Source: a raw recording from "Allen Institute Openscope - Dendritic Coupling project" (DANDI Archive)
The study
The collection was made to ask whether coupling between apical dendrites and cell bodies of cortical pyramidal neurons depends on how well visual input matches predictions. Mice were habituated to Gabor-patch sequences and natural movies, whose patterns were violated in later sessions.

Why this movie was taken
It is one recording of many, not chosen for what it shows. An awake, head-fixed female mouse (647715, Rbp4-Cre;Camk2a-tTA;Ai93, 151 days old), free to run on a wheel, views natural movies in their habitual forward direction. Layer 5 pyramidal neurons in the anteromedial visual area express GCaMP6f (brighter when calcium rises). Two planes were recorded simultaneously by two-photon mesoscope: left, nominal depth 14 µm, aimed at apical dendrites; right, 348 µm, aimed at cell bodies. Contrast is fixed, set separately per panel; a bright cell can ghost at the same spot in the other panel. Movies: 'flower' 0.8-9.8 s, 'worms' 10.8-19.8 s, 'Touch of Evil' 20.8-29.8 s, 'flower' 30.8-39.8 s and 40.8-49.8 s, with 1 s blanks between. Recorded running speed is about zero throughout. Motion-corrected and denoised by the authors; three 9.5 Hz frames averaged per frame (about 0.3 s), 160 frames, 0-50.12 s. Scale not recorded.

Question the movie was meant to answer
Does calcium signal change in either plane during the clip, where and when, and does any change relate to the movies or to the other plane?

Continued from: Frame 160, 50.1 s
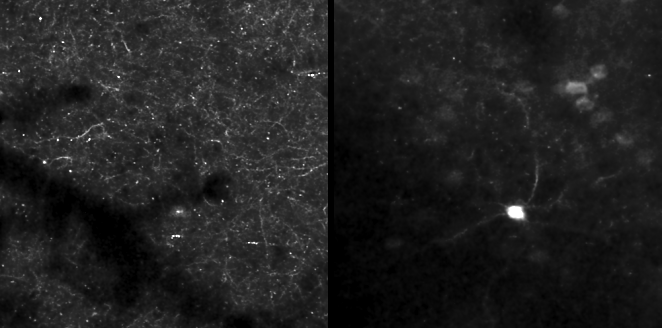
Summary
Layer 5 neurons receive feedback mainly on layer 1 tufts and much local and feedforward drive nearer the soma. Backpropagating spikes and dendritic calcium spikes can link the two compartments; in mouse visual cortex almost every tuft event has a somatic one, while about 40% of somatic events fade before the tuft (PMC6974354). Here both planes were active throughout, mostly in brief, cell-specific events that recurred.

Two somata showed repeated, selective links to layer 1. The cell below the brightest soma fired about ten times, and at least a few of its scattered short tuft segments rose with most events. A clustered soma fired at 1.6, 5.4, 13.9, 23.0, 34.4, 39.1, 47.0 and 49.2 s; its own segments rose clearly at 13.9, 23.0, 34.4 and 47.0 s and only partly otherwise. When only one of the two fired, as at 18.0 or 23.0 s, only its own group lit.

The brightest neuron, quiet until about 22 s, then fired in trains peaking near 25.8, 26.8, 32.8, 35.6, 38.8, 40.7 and 49.5 s. Tuft flares accompanied some of these, but mostly in different branches each time. A long tuft dendrite flared at 0.6, 8.2 and 18.3 s, and weakly at 15.1 s, without a consistent soma, so its parent probably lies outside the deep plane.

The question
Largely yes. Calcium clearly changes in both planes: in many layer 1 branches, and deep in the brightest neuron, the clustered soma, the lower cell, a hooked process and several other somata, with large bursts at 6.9, 15.4, 17.3, 20.2 and 47.6 s. The planes are related for the lower cell and the clustered soma, whose segments sit away from the matching spot and so are not ghosts. Other joint rises, such as 6.6, 18.9 and 47.6 s, were single or weakly repeated. The vessel-side branches at 34.0 and 48.9 s ignored most of the clustered soma's bursts and fit a feathery patch of out-of-focus neurites better, at least at 34.0 s. No branch reliably followed the brightest neuron. Membership is inferred from timing, not traced.

Movie locking is unproven. The 0.6 s flare probably preceded the 'flower' onset, and onset and offset responses did not repeat. The lower cell fired about 6.5 s into all three 'flower' showings, but also about 7 s into the other movies. Tuft flares 7 to 8 s into the showings used different branches. Every movie was in its habitual direction, so prediction violation was not tested.

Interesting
1. The clustered soma's segments rose fully with some bursts (13.9, 23.0 s) and weakly with others of similar size (49.2 s). Tuft invasion may depend on spike frequency or local inhibition. Confidence is moderate for the difference, low for the cause. Tracing the cell through a z-stack, then recording both compartments faster with tuft inhibition blocked, would test this.

2. The brightest soma takes seconds to recover after its trains, while its dendrites fall within about a second. Its core stayed saturated from about 36 to 42 s, was nearly back to its early size by 48.5 s, and was enlarged again at 50.1 s. Lower surface-to-volume ratio or heavy indicator buffering could explain this; the recovery argues against irreversible overload. Saturation limits the measurement. Unsaturated imaging and repeat sessions would help.

3. A short beaded layer 1 neurite, inconspicuous at 0.0 and 35.0 s, brightens at 40.7 s, dims, and reaches about twice its resting level at 46.0 s, staying raised at 50.1 s. It may be an active axon or a dendrite holding local calcium; drift into focus is less likely because its rises are abrupt. Confidence is low. Co-imaging a calcium-insensitive structural label would separate these.

